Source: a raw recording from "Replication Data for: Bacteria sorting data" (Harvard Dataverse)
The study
Group A Streptococcus is carried by flow through device 1, a deterministic lateral displacement (DLD) sorter, a microfluidic pillar array that separates particles by effective size. The species is non-motile, so movement is passive. Strain, flow rate and whether the bacteria were alive are not recorded.

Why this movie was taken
It is one of several short clips of passages along pillar rows; others show two outlets and an outlet reservoir. The authors cropped it to about two rows, in what is inferred to be the array section with the first critical diameter. Flow runs left to right. Large fixed circles are pillars, not cells; small moving objects are inferred to be bacteria or clusters. No stain or stimulus is recorded. Top: transmitted light (inferred brightfield), 40X by file name. Bottom: the same frames, lightly smoothed, with static background and pillar vibration subtracted; mid-grey is no change, dark and bright are optical contrast, and faint pillar outlines are artefacts. All 177 frames of the clip are shown; frame interval, duration and pixel size are unknown. The source is JPEG-compressed, with one fixed contrast per panel.

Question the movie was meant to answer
What path do the carried objects take relative to the pillar rows?

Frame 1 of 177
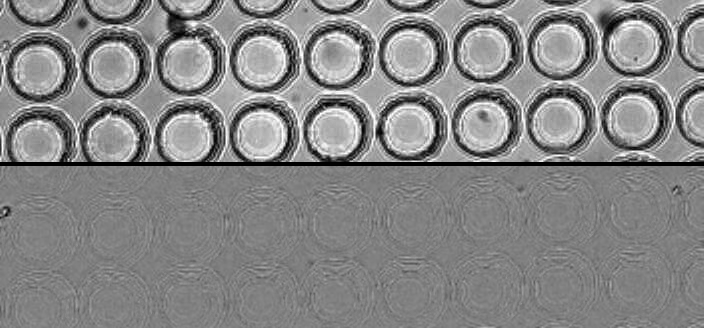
Group A Streptococcus cells are being carried through a sorter by flow alone, since they have no flagella. These cocci divide in successive parallel planes and often stay joined, so a culture typically holds single cells, pairs, chains and clumps. That makes shape part of the question: a chain can present its narrow width or its full length to a gap, depending on how it turns in the shear.

The pillar rows climb slightly downstream, tilted relative to the flow. In DLD generally, an object smaller than the critical diameter stays within its streamlines and periodically slips across a row (zigzag mode). A larger one has its centre pushed out of the streamline next to the pillar and is bumped along the tilted row. The movie tests which path these bacteria take.

At this moment the array is sparsely occupied. One compact, slightly elongated object is entering at the upstream edge, beside the upper shoulder of the first pillar in the upper complete row; it is probably a pair, short chain or small cluster, though individual cocci are not resolved. A smaller, fainter one lies far downstream, near the gap before the last pillar of that row. Dark material fixed to some pillars cancels in the subtracted panel, so it is stationary. One frame cannot reveal either object's mode.

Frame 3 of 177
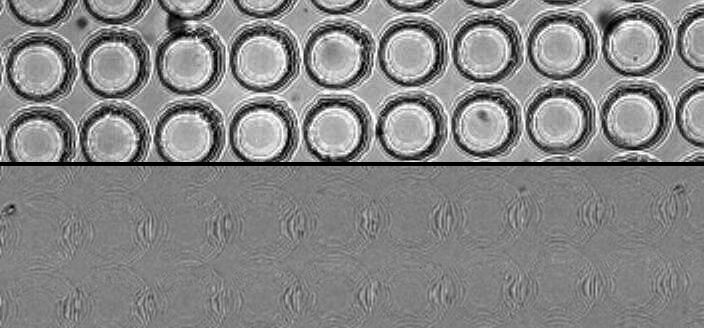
The bacterial objects drift downstream, as expected for passive cells carried by the flow. The larger one, at the upstream edge, advances about 0.06 of a pillar spacing and rises slightly as it approaches the first pillar's upper shoulder. This fits fluid curving around the pillar, but it is too short a step to separate bumping from simply following a streamline. The object still looks elongated, its long axis roughly along its path; any turning is too small to be certain of. If it is a pair or short chain, this pose would present its narrow width to the pillar, probably making it behave as a smaller particle than its length suggests.

The downstream object covers less than half that distance, and a fainter spot farther upstream in the same lane about as little. Both are probably in slower fluid: the downstream object sits low in the gap between two pillars, and the faint spot may also lie near the channel floor or ceiling, out of focus. The stripes between neighbouring pillars are vibration residue, not bacteria.

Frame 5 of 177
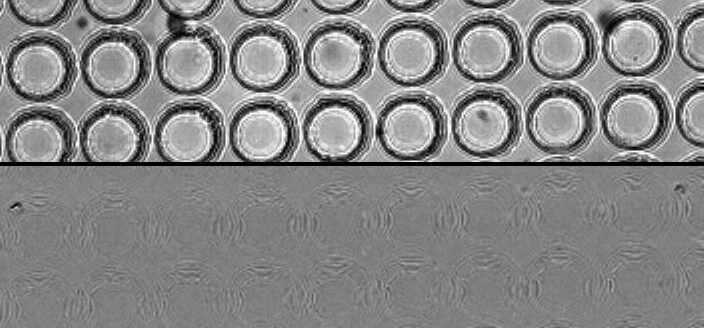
The larger bacterial object is climbing the upper upstream shoulder of its first pillar at an almost unchanged pace. It advances about 0.06 of a pillar spacing, as in its previous step, while still rising. It has therefore not yet clearly left the slow zone at the pillar's upstream face, where fluid must divert before it reaches the narrow gap above. The object keeps closer to this pillar than to the one above it and looks more drawn out along its path, as a short chain or pair aligned by shear would, although slight tilt or focus change could look similar. Bumping and zigzag motion can share this approach, so its mode is still open.

The downstream object creeps on by about 0.02 of a spacing, within error of its earlier drift. It lies low in the gap before the last, cut-off pillar, so it is probably in the slow fluid sheltered between pillars, though brief wall contact is possible. The faint spot behind it moves slightly farther, suggesting that it too is carried.

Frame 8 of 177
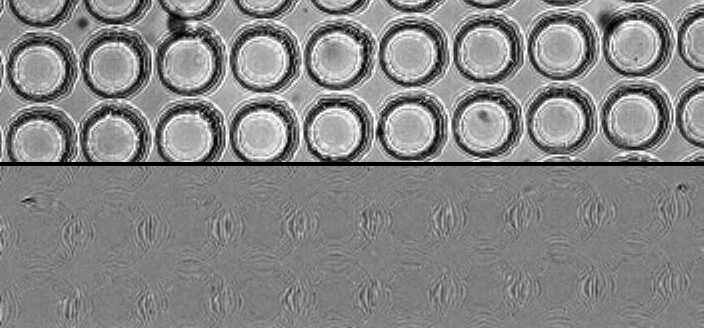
The larger bacterial object is speeding up as it comes over the pillar's upper shoulder. It covers about a sixth of a pillar spacing in three frames, each step a little longer than the last, so it is now leaving the slow upstream zone for the constriction, where the same flow must pass through a narrower width. It is also turning. Its long axis, inclined before, now lies nearly along the flow, following the pillar's curve. Shear near the wall would probably hold a pair or short chain in this pose, with its narrow width toward the pillar. That small effective width would favour zigzagging, but only its path past further pillars can show the mode.

The downstream object creeps forward by only about 0.02 of a spacing in the same three frames, steadily enough that it is probably not stuck. It sits deeper in its gap than the larger object did at entry, where fluid is slower. The faint spot behind it covers about twice that distance.

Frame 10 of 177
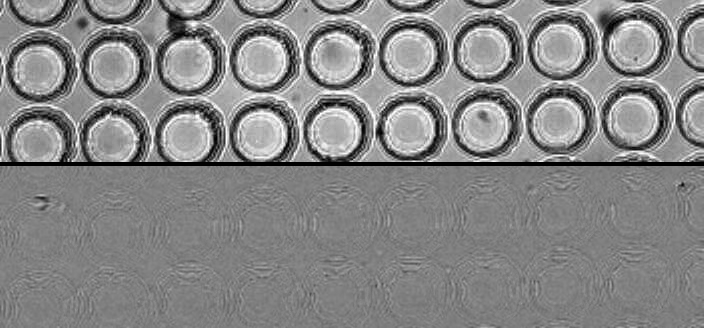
The larger bacterial object has reached the crest of its pillar, the narrowest part of the passage and the place where a DLD array effectively measures a particle. It covers about a fifth of a pillar spacing in two frames, nearly twice its pace on the shoulder and its fastest so far, as expected for fluid squeezed through the constriction. Its rise has ended and its long axis lies roughly along the flow, parallel to the pillar wall; any slight descent is too small to trust.

The object is not pressed against the lower rim: its centre passes close to midway between this pillar and the one above, although dark optical edges hide the true walls. The row climbs only about 1 in 24, so even a particle following the fluid should slip across it only about once in 24 pillars. The coming gap alone will not decide the mode; a crest position that shrinks toward the row, pillar after pillar, would point to zigzagging.

The downstream object barely advances but edges upward around its pillar's shoulder, so brief wall contact remains possible. The faint spot behind it still creeps forward.

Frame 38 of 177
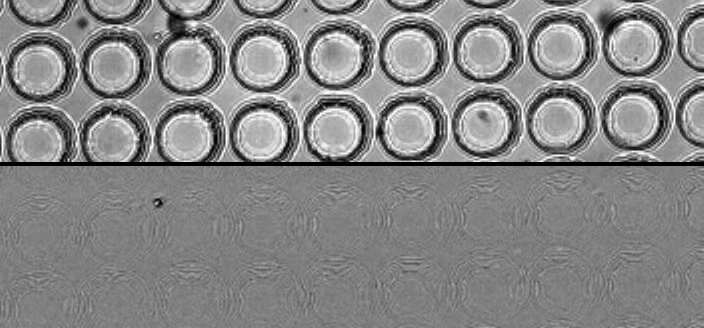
The larger bacterial object has passed over the second pillar and now sits in the gap before the third, level with that pillar's upper shoulder, after travelling about one and a half pillar spacings. It moved quickly over the second crest, then slowed to roughly a quarter to a third of that pace as fluid spread into the gap. It sank slightly around the rear shoulder, then levelled off. It crossed both crests at nearly the same distance above the row line, close to mid-opening, which is compatible with bumping. On such a gentle tilt a zigzagging particle would also pass many pillars between crossings, so two crests cannot settle the mode.

The object turns as it goes. Behind the first pillar its outline stayed elongated while its axis swung from along the flow to about 70 degrees across it, so it was rotating in the plane of view, as a pair or short chain does when the shear changes around a pillar. Focus change alone would not swing the axis. In the second gap it looks compact and ring-like, which could be an end-on view, a curved chain or defocus.

The original far-downstream object left the field at the downstream edge around frame 21, so it too was carried out.

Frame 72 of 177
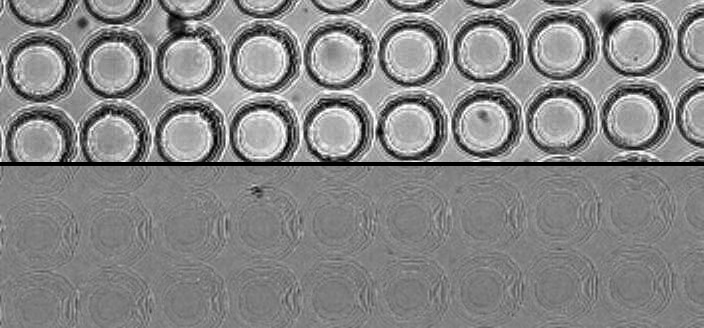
The larger bacterial object has stayed above the row past the third pillar and is now being drawn up the fourth pillar's upstream shoulder, almost to its crest. It repeats the earlier rhythm in a stronger form: it creeps through the widened gap at about a hundredth of a spacing per frame, then moves about five times faster as fluid converges on the constriction. Going from the third crest to the fourth takes about 26 frames, against 17 and 21 for the two earlier passages.

The slow passage goes with a deep one. In the gap behind the third pillar the object sank roughly 0.07 of a spacing closer to the tilted row line than at the same place behind the second, so it probably entered slower fluid sheltered between the pillars. A particle beginning a zigzag crossing could start this way. It did not continue down, however: on the fourth shoulder it is back at about the height it had at the same place on the third, which fits bumping better than steady loss of offset.

The object looked compact or curved in the gap and more drawn out near the crest. A pair or short chain turning in shear could explain this, although overlap with the pillar's dark rim also distorts its outline.

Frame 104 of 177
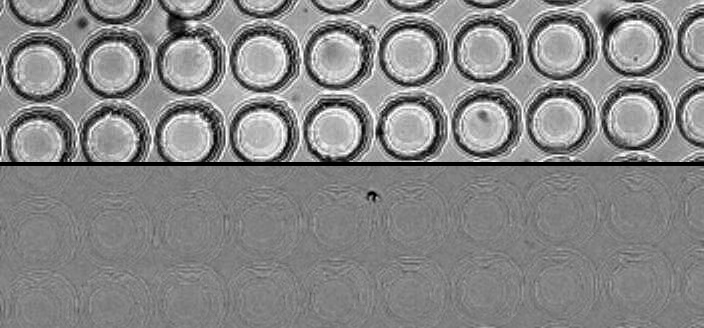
The larger bacterial object has been carried over the fifth pillar and is slowing as the passage widens behind it, so it has still not crossed the row. From the crest it covers about half a pillar spacing while sinking roughly a tenth of a spacing around the rear shoulder, and its last steps are only about a third of its pace at the crest. This repeats the rhythm behind the second pillar: fluid fans out into the gap and the passive object follows it down.

The object crossed the fourth and fifth crests at the same distance above the tilted row line, to within about 0.01 of a spacing, so it climbed with the row there even though its depth in the gaps varies. That is what bumping predicts. A slow zigzag remains possible, since a streamline follower would lose only a few hundredths of a spacing over this many pillars.

The outline goes from drawn out along the rim, through tilted downward, to compact and darker in the gap. A short chain or pair is probably turning with the shear, though moving through focus could look the same.

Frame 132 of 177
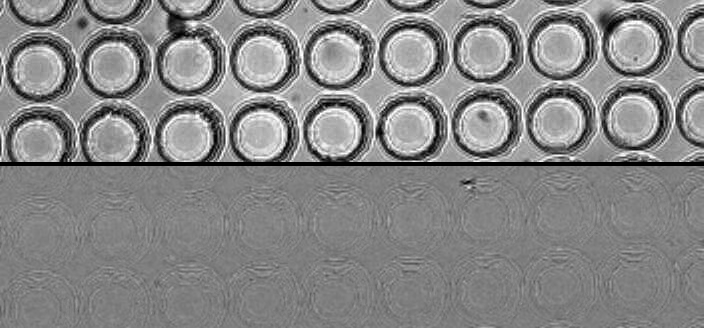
The larger bacterial object has passed over the sixth pillar and is being drawn up the seventh's shoulder, still above the row, so the sixth pillar is compatible with bumping. At matching places behind the fifth and sixth pillars, it sits about 0.08 of a pillar spacing higher the second time, while the row climbs only about 0.04, so it passes through the second gap less deeply. At the crests its distance from the row line is unchanged within error. With so gentle a tilt, a zigzagging particle would cross only about once in 24 pillars and would climb with the row in between. Neither the missing crossing nor the climb alone is strong evidence, then; the steady crest position is the better sign that the wall keeps its centre outside the innermost streamlines.

The flow rhythm persists: it creeps through the widened gap, then nearly doubles its pace as fluid converges on the seventh crest. Having sunk less, it also passes through sooner than through the gap before, probably because it stays in faster fluid. Approaching the crest, the object changes from curved and tilted to thin and aligned with the flow. A pair or short chain is probably rotating in shear, although rim overlap hides its true outline.

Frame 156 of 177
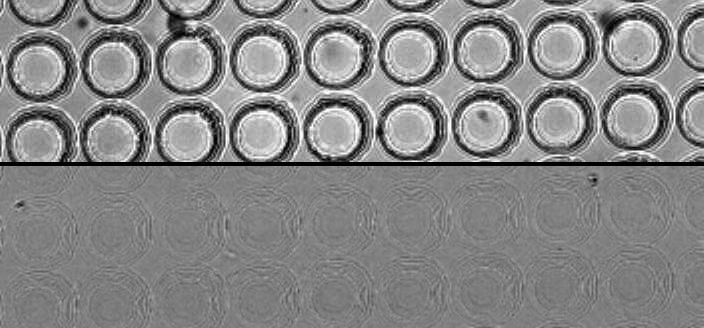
The larger bacterial object has now cleared the eighth pillar without crossing the row, and its path still favours bumping. Its distance above the row line at the seventh and eighth crests matches the earlier crests within position error, though a slow zigzag is not excluded. It took only about 15 frames between these two crests, its quickest passage yet, and sank little in the gap between them. It moved quickly over the eighth crest, then slowed by about a third as fluid spread again.

Behind the seventh pillar it turned clearly. Its outline stayed long and narrow while the axis swung from along the flow to nearly 70 degrees across it, and in the open gap it looked lumpy, like a few joined units. This favours a short chain rotating in the plane of view over a focus change. Its compact look behind the eighth pillar is less trustworthy, because it runs into dark material fixed beside the ninth.

A second object, probably another bacterium or small cluster, has entered upstream. It creeps about a quarter spacing up the first pillar's shoulder, close to where the first object began. Such similar entry makes it a useful test of whether the path depends on size and shape.

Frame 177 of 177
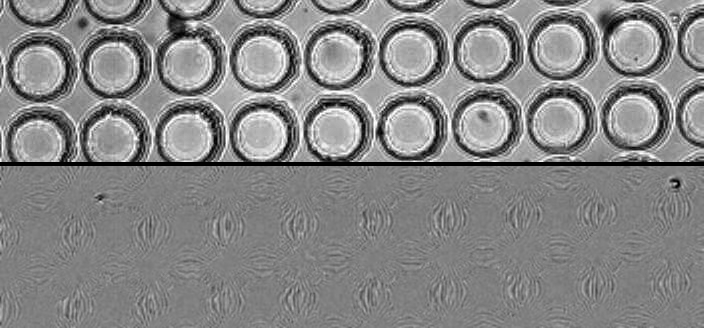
The larger bacterial object has passed over the ninth pillar without crossing the row, again slowing to about a third of its crest pace as fluid spreads into the gap. At matching places behind the eighth and ninth pillars it sits about 0.03 of a spacing lower while the row climbs about 0.04, so it has sunk deeper into this gap. Such depth varies from gap to gap, and the object came back from similar dips before. At the ninth crest it stood as far above the row line as at the eighth, or slightly farther. Bumping is still the likelier mode, but nine pillars cannot exclude a slow zigzag.

Behind the ninth pillar it catches up with a faint, slower object in the same lane. Being faint and slow, that one is probably near the channel floor or ceiling.

The larger object's outline goes from elongated at the crest, through steeply tilted, to a curved shape with a bright centre. A short chain turning or bending fits; defocus could also produce the ring.

The second object also stays above the row. It creeps through the first gap, then speeds up and thins along the second pillar's shoulder, rising about 0.07 of a spacing between matching places. Its similar rhythm suggests that both are passively carried, but one pillar passage cannot reveal its mode.

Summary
Group A Streptococcus, which cannot swim, is carried passively through the array, where flow and pillar walls set its path. The larger object, probably a pair or short chain, enters at frame 1 and reaches the first crest by frame 10. It passes above the third pillar after frame 38, approaches the seventh at frame 132, and lies behind the ninth at frame 177, without crossing the row. Each pillar repeats a cycle: the object creeps through the widened gap, accelerates and aligns along the shoulder, then slows and sinks behind the crest. In the gaps it is sometimes compact and sometimes long and steeply tilted across the flow.

In-focus traffic is sparse: one object between the third and fourth pillars, around frames 57–67. Several fainter objects also creep through both lanes. Two followed in the upper lane need about 35–45 frames per pillar, against 15–26 for the larger object, and are probably nearer the floor or ceiling. The larger object catches one of them around frame 171. A second, smaller-looking object enters shortly before frame 149 and nears the second crest at frame 177. The first downstream object left around frame 21.

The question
The movie answers partly. The larger object follows the upper side of one row past nine pillars. At all nine crests its centre lies 0.50–0.52 of a spacing above the row line, with no trend, close to the middle of the visible opening. The climb alone is weak evidence, because a zigzagging particle also climbs while confined between two rows. The steady crest position is stronger: with this tilt, about 1 in 24, a particle following its streamline from mid-opening should lose roughly 0.03–0.05 of a spacing over eight pillars. Bumping is therefore likely but unproven, since crossings could be about 24 pillars apart, rim overlap blurs the crest positions, and the true gap is uncertain. The second object remains undecided.

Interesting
1. The larger object rotates in step with the pillars. Behind the first and seventh pillars (frames 12–20 and 136–145) its outline stays elongated while the axis swings from along the flow to nearly 70 degrees across it. A chain may pass each crest narrow side to the wall, which would reduce its effective size. Confidence in turning is fairly high there, lower in gaps where it looks ring-like. The usual DLD formula (PMC8951003), with the gap judged from the rims, puts the critical diameter near 0.04–0.06 of a spacing, below the object's imaged length of about 0.2. Fast, higher-magnification imaging at several focal depths, with singles, pairs and chains compared, would test it.

2. The second, smaller-looking object approaches the second crest (frame 177) at nearly the same height above the row as the larger one at the first (frame 8). Width or orientation may matter more than apparent size, or both may simply have entered in one lane. Confidence is low. Tracking many labelled cells of known chain length over more than 24 pillars would test it.

3. Transit time follows how deeply the object sinks between pillars: about 26 frames from the third crest to the fourth, where it sinks most, but 15–17 over the last three passages, where it sinks least. Slow sheltered fluid between pillars would explain this. A pump change is unlikely, because a faint object kept a nearly even 36–40 frames per pillar throughout. Confidence is moderate. What sets the depth, perhaps orientation, could be tested with tracer beads tracked alongside, with depth measured.

